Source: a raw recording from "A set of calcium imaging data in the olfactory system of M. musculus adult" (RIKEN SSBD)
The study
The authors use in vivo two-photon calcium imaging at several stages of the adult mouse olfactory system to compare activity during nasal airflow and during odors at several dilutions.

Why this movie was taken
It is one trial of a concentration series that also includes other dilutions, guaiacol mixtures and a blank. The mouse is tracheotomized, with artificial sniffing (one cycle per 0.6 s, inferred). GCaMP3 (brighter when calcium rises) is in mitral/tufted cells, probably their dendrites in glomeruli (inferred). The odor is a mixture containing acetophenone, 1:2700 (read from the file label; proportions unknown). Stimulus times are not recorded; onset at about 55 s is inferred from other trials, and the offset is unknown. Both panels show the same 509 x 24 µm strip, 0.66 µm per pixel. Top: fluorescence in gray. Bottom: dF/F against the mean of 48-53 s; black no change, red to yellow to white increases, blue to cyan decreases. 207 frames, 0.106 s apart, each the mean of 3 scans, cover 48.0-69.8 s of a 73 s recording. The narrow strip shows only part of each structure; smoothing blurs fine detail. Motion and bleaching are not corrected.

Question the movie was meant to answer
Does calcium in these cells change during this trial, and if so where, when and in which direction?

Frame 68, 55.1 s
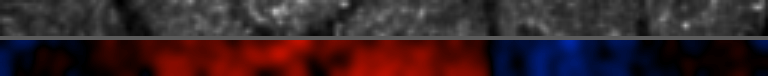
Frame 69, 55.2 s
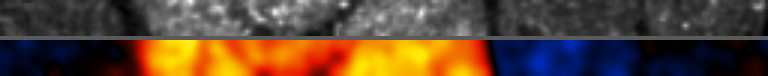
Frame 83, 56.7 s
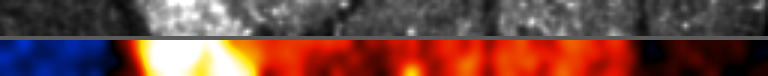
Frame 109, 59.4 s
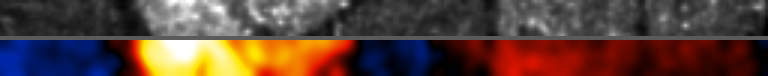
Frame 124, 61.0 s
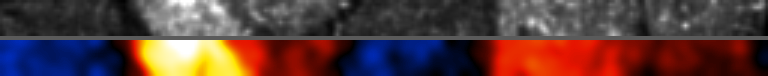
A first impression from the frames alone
A strongly excited glomerulus flips to suppression that deepens after odor offset, outlasts it by about 7 s, then recovers level and sniff rhythm together. Seen: calcium rises to about 140% near 55.6 s. The core is below baseline by 57.3-57.7 s, at about -13% by 58.4 s and near -15% from 63 to 66.5 s. That is deeper than during the odor, after the middle domain has already switched off at 61.2-62.2 s. Sniff swings are nearly absent at the low, and level and swings return together from about 67.3 s, overshooting to 13% at 69.7 s. Notes: other odor trials repeat the burst and dimming, and the blank does not. Inference: periglomerular inhibition is one reading. Another is that sensory neurons with this receptor fall silent through depolarization block, adaptation or an after-hyperpolarization. Because airflow and odor would act on the same neurons, this would also remove the airflow rhythm, and both would return together as the neurons recover. The deepening after odor fits neuronal after-suppression at least as well as lateral inhibition from neighbours that are fading.

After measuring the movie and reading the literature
After an odor burst, one glomerulus goes silent
In four of four odor trials in one mouse, and not in the one blank trial, a spot in the smell-processing part of the brain fired a strong burst, then dropped below its resting level and lost its air-flow rhythm until about 4-8 seconds after the odor ended; what causes the silence was not tested.

What cannot be tested comes first: these movies contain no sensory terminals, drug block, sniff trace or deliberate odor pulse during the low. The silence is seen; its cause is not.

Before odor, the visible domains pulse with artificial sniffs near 1.6 Hz. With odor, the third domain, G3, bursts to +140% and falls below baseline by 57.7 s. It reaches about -15% at 63-66.5 s. Its sniff swing drops from about 10 points to 0.1-0.4 after offset and returns to 10; level is half recovered at 68.2 s. Offset is inferred from neighbours, near 61.3-61.75 s. The burst, undershoot, rhythm loss and outlasting low occur in 4 of 4 odor trials and 0 of 1 blank, in one glomerulus of one mouse. Shifts of half a pixel or less, kept texture and active neighbours exclude focus, motion and bleaching. Averaging three scans could not erase a 0.6 s rhythm. The depth depends on display scaling.

The title's deepening after offset does not generalize. The step at offset is -12.8 points in this movie but -1.7 to -3.1 in the other three, inside pre-odor drift (largest 4.5). In this movie it mainly ends a run of sniff-timed pulses at 59.4-61.2 s. These are not spill-over, but their phase lies near G3's own airflow phase, so whether odor or airflow drove them is open.

I favor adaptation of the sensory input with after-suppression, at about 40%. It fits the burst, the outlasting silence and the lack of a visible response when the blank shows an offset transient. Against it, near-baseline pulses returned in one trial and then vanished at offset, and G1 goes silent without any burst. Joint return of level and rhythm (r 0.92-0.98) does not discriminate, since GCaMP3 nonlinearity could produce it. Inhibition remains at 33%: guaiacol trials show G3 inversely related to G4 (-0.73, -0.90), acetophenone trials barely (-0.09, -0.38), and glomeruli outside the strip are unseen. Depolarization block is less likely because relief by falling odor predicts the reverse order, but that rests on one trial.

The nearest known work, PMC8059884, reports biphasic glutamate input and M/T suppression inherited from it. What remains is a modest new case: several seconds of lost airflow rhythm after odor, with joint recovery. PMC4585128 and PMC7198493 supply related habituation and silencing. The probable source paper was not readable and may plot these trials. Imaging sensory terminals in this glomerulus, with odor pulses and airflow pauses during the low, would decide.

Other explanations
1. Circuit or presynaptic inhibition, within the glomerulus or from glomeruli outside the strip: 33%. For: G1 and early G4 are suppressed without a prior burst; the second silence in the main movie starts at offset, as a new inhibition would. In the guaiacol trials G3 correlates with G4 at -0.73 and -0.90, compatible with lateral inhibition, though two monotonic trends also give this. Against: in the acetophenone trials G4's correlation is only -0.09 and -0.38, and G3 stays low with G4 at baseline. Unseen glomeruli cannot be excluded.

2. Sensory depolarization block, perhaps held by residual odor: 13%. For: burst then silence is known in OMP-knockout neurons (PMC7198493); G2 or G4 stays excited for seconds after offset, so odor may linger. Against: pulses return in odor and vanish when it stops (1 of 4 trials), the reverse of relief by falling odor; silencing there was in knockouts.

3. M/T after-hyperpolarization: 10%. For: follows a strong burst. Against: pulses return before the deepest low in 1 of 4 trials; no membrane data.

4. Focus, bleaching, motion, neuropil or processing artefact: 4%. Against: local, reversible, absent in the blank, shifts 0.5 px or less; spill-over excluded.

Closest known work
NEAREST: PMC8059884 (passages opened). Same: biphasic excitation then suppression in glutamate input to M/T dendrites (3.5% of glomerulus-odor pairs); suppressed M/T calcium with reduced glutamate. Left as new: a low lasting about 4-8 s after odor with loss and joint return of the airflow rhythm, in one glomerulus of one mouse; not found in the passages read.

PMC4585128 (opened): M/T glomerular responses reduced after odor, attributed to the periphery; differs in 30 s odor, minutes of recovery.
PMC7198493 (opened): sensory neurons silenced after bursts by odor or air puffs; differs: OMP knockouts.
PMC11908152 (opened): excited and suppressed M/T glomeruli across dose, modelled by inhibition between glomeruli; differs: dose curves.
PMC7335155 (opened): mixture antagonism in sensory neurons; may bear on G1.
PMC6597857 (opened): inhalation-linked suppression, incomplete odor clearance.
PMC3610170 (opened): habituating M/T responses predicted from sniffs.
PMC5890244 (opened): sister M/T diversity, first sniff only.
PMC13116878 (opened): airflow contributes to basal glomerular activity.

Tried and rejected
- Drift, focus, bleaching: rejected. Spill-over of neighbour pulses into G3: rejected.
- 'Deepens after odor offset' as a general rule: rejected; beyond drift in 1 of 4 trials.
- Late pulses as proof of odor drive: withdrawn; phase does not separate odor from airflow.
- Neighbour correlations: inconsistent in sign and size (G4 -0.09 to -0.90; G1 -0.38 to +0.85; G5 -0.51 to +0.70); undecided.
- Dose law: Acp recovers later and Gua slightly earlier at the higher dose, one trial each; no claim. Post-burst depth does not follow peak: peaks 126-140%, floors -16 to -23%.
- First blank null was invalid because it included the blank's evoked response; replaced in a check.
- G1 recovery times from my script began at 63.5 s and are invalid; its separate release time, 61.3-61.6 s, is used. 'Minimum swing' is biased low; sinusoid fits replace it.
- Two last searches refused at the limit.

